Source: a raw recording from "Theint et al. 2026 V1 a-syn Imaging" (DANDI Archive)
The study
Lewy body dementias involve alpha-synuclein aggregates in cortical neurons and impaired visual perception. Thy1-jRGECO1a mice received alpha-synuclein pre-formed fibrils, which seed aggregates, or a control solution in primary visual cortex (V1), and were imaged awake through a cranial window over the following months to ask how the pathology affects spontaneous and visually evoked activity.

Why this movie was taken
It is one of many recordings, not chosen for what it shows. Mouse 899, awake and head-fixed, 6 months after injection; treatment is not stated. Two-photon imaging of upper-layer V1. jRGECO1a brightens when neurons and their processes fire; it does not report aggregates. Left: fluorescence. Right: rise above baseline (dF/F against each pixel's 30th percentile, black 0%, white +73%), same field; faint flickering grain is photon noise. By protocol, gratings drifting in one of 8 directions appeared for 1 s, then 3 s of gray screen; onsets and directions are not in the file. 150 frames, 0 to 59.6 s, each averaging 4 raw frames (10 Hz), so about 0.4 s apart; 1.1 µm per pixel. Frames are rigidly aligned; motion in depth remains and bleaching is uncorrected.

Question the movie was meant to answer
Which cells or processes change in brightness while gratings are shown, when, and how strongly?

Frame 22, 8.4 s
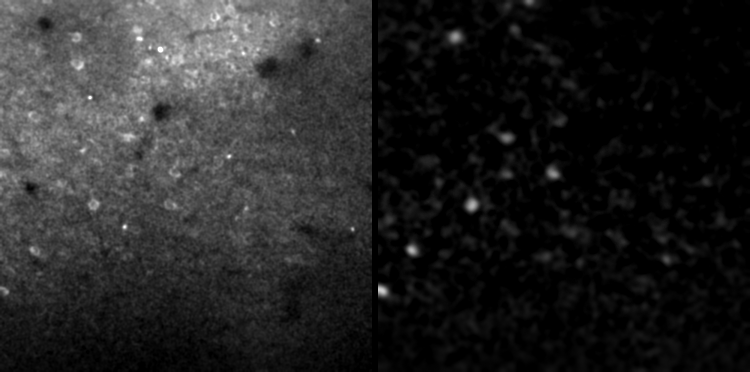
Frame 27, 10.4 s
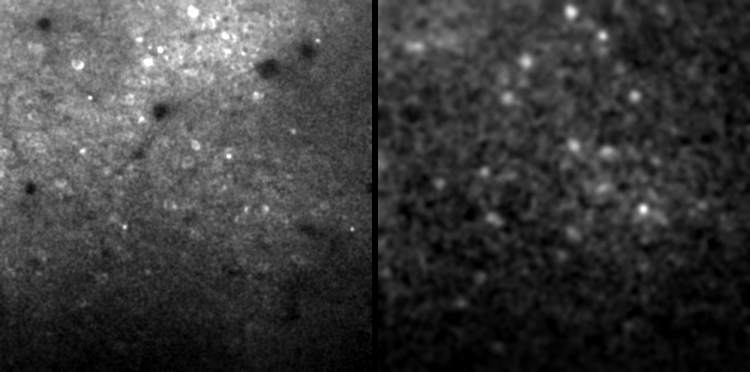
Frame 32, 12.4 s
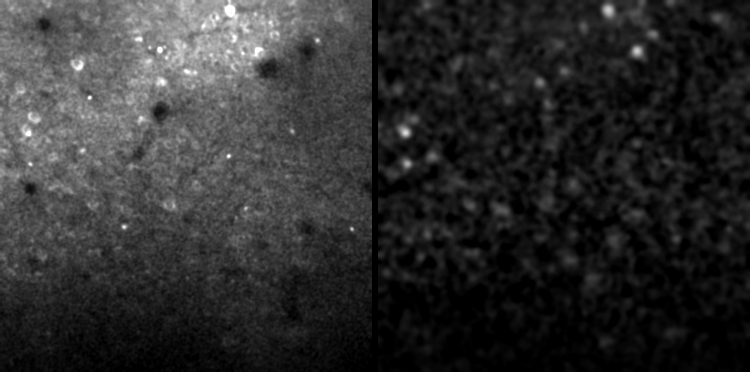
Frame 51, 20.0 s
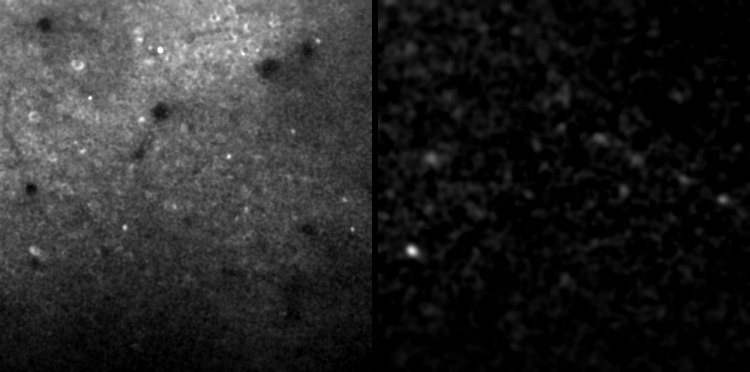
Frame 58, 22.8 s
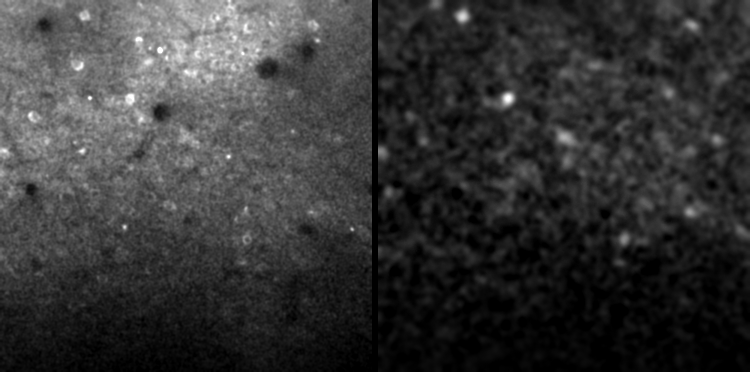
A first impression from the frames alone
Shared neuropil activity tends to be high before an inferred grating onset and to collapse 0.4-0.8 s after it, leaving a sparse set of bright somata. Seen: the steepest neuropil losses fall just after the inferred onsets (3.6 s plus multiples of 4 s). At 8.4, 24.4, 40.8 and 56.0 s, a few somata stand out on near-black neuropil. The notes treat waves as unrelated to gratings because their rises are irregular, but their endings may be better aligned. Established: stimulus onset can quench shared cortical variability. Inference: a grating may desynchronise V1, ending an ongoing wave while tuned cells fire. If so, the visual effect on neuropil is suppression, which averaging of rises would miss. Collapses at 9.6, 30.8 and about 15 and 50.8 s do not fit, so chance alignment is possible.

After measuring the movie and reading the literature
Visual cortex background glow drops during gratings
In 2 of 4 grating movies (two of three mice), the diffuse glow of nerve-cell processes in visual cortex peaked at about the start of each striped pattern and fell within about a second, while pattern-selective cell bodies were still lit; the data do not show that the pattern switches off an ongoing wave.

The first reader suspected that shared neuropil activity is high before each grating and collapses soon after, and proposed that the grating ends an ongoing wave. The fall is stimulus-locked in 2 of 4 grating movies. The mechanism is not established, and two things must be said first: the needed alignment to a stimulus log cannot be run, and the test for quenching went against it in 3 of 4 movies.

The onset was only a guess, so I tested it. Soma patterns recur 32 s (eight trials) later, but only from 3.6 to 0.8 s of the 4 s cycle, in 4 of 4 grating movies and 0 of 2 black-screen movies. The guess was right to about one frame.

Against that clock, neuropil in the main movie peaks in the onset frame (+5%) and is about 3% below its mean 0.8 to 1.6 s after onset. Thirteen of 14 trials fall, 7 of them by more than 5%. With level and slope accounted for and only fluorescence-proportional change used, the fall remains (p=0.005; 0.040 allowing any phase). Stable puncta and image sharpness do not follow it.

Replication is mixed. Another mouse (032) shows it in 14 of 14 trials. A second movie of the same mouse (221) does not (7 of 14). A third mouse (047) looked convincing until split by brightness: its cycle is a uniform added offset, probably screen light. Anyone averaging neuropil in this dataset should check for this.

Did the grating end a wave? Trials with high neuropil beforehand fall more, but regression to the mean predicts that. Spread across trials falls in the main movie and rises in the other three. Ongoing fluctuations forget themselves within about a second at every phase. Pre-onset elevation is small. Bright somata at the four cited times number 1, 9, 3 and 7 (mean 2.0), and the black-screen movie of this mouse shows bright somata after spontaneous falls too.

The simplest account is an evoked response, onset peak then fall, added to ongoing activity. Widefield work in awake mice reached the same additive, non-quenching conclusion (PMC6510533), and grating-driven coherent neuropil is established (PMC5519560). Left as new is that neuropil falls while tuned somata are near their peak, in 10 of 12 held-out trials of the two positive movies. Inhibition is untested, and slower somatic calcium could contribute. Four-frame averaging limits timing to 0.4 s. The source paper could not be read and treatment is unknown, so nothing is claimed about alpha-synuclein.

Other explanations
1. Grating actively ends an ongoing wave (reader's reading), about 12%. For: variance drops in the main movie (0.62); high-pre trials fall more (-10.0 v 0.2%). Against: regression to the mean predicts the latter; variance rises in the other 3 grating movies; in 032 a sharp onset transient (+5.1±1.2%) accounts for much of the fall.
2. Anticipation, or rebound from the previous dip, gives the pre-onset rise, about 8%. For: pre above mid-gray in 10/14 trials in both 222 (2.2±1.7%) and 032 (1.8±0.9%). Against: small, 0.7±1.4% in 221, and one frame of onset uncertainty could feed it.
3. Slower calcium decay in somata than in neuropil explains bright cells left on dark neuropil, about 50% as a contributor, not exclusive of the main reading: seen in the black-screen movie too.
4. Screen light: likely in 047 (additive 13.65 raw units at onset); not the main cause in 222 and 032.
5. Depth motion, laser or blood absorption, <5%.
6. Chance alignment, about 10%: main p=0.040 allowing any phase, and absent in 221; against it, 032 (p=0.001).

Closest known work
Nearest: PMC6510533 (passages opened): widefield voltage and calcium imaging in awake mice; ongoing bilateral activity continues through visual responses, adds to them and is not quenched at onset. It predicts the additive reading favoured here. Differs in scale, task and the absence of a two-photon neuropil/soma split.
PMC5519560 (passages opened): two-photon V1 L2/3 neuropil is strongly and reliably driven by moving gratings and coherent over 200 µm. Differs: 600 ms stimuli, OGB/GCaMP6s; no fall during the stimulus in the passages read.
PMC11002944 (passages opened): visual stimulation in Thy1-GCaMP6s mice gives widefield activation and depression of balanced size; 10 s stimulation.
PMC5971207 (abstract only): stimulus onset quenches correlated variability; ours does not consistently fall.
PMC8643497 (passages opened): fibril-seeded mice, raised activity and synchrony in S1; no grating-locked neuropil in the passages read.
Left as new: only that, in 2 of 4 movies, neuropil falls while tuned somata are still active within a 1 s grating.

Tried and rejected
An unlogged 4 s clock was not trusted until 32 s recurrence of soma patterns fixed the response window; 16 s recurrence is weaker. Raw neuropil suggested 3 mice; separating additive from proportional change removed 047. The earlier level-corrected pool included 047, so it was rerun on the proportional part per movie. Pooled dip below mid-gray: not significant (-0.9%, p=0.16). An earlier raw level-matched test in the main movie gave p=0.06.
PROCESSING. Averaging 4 raw frames limits timing to 0.4 s and could smear an onset transient into the frame before it; it cannot create a 4 s lock. The dF/F panel's 30th-percentile baseline and damping exaggerate 'near-black' neuropil; the measurements use the left panel, converted from its display contrast. The 60 s excerpt gives only 14 to 15 trials and may have been chosen by activity, so the shared phase of clips relative to their start was not interpreted. Searches in checks found no identical finding.

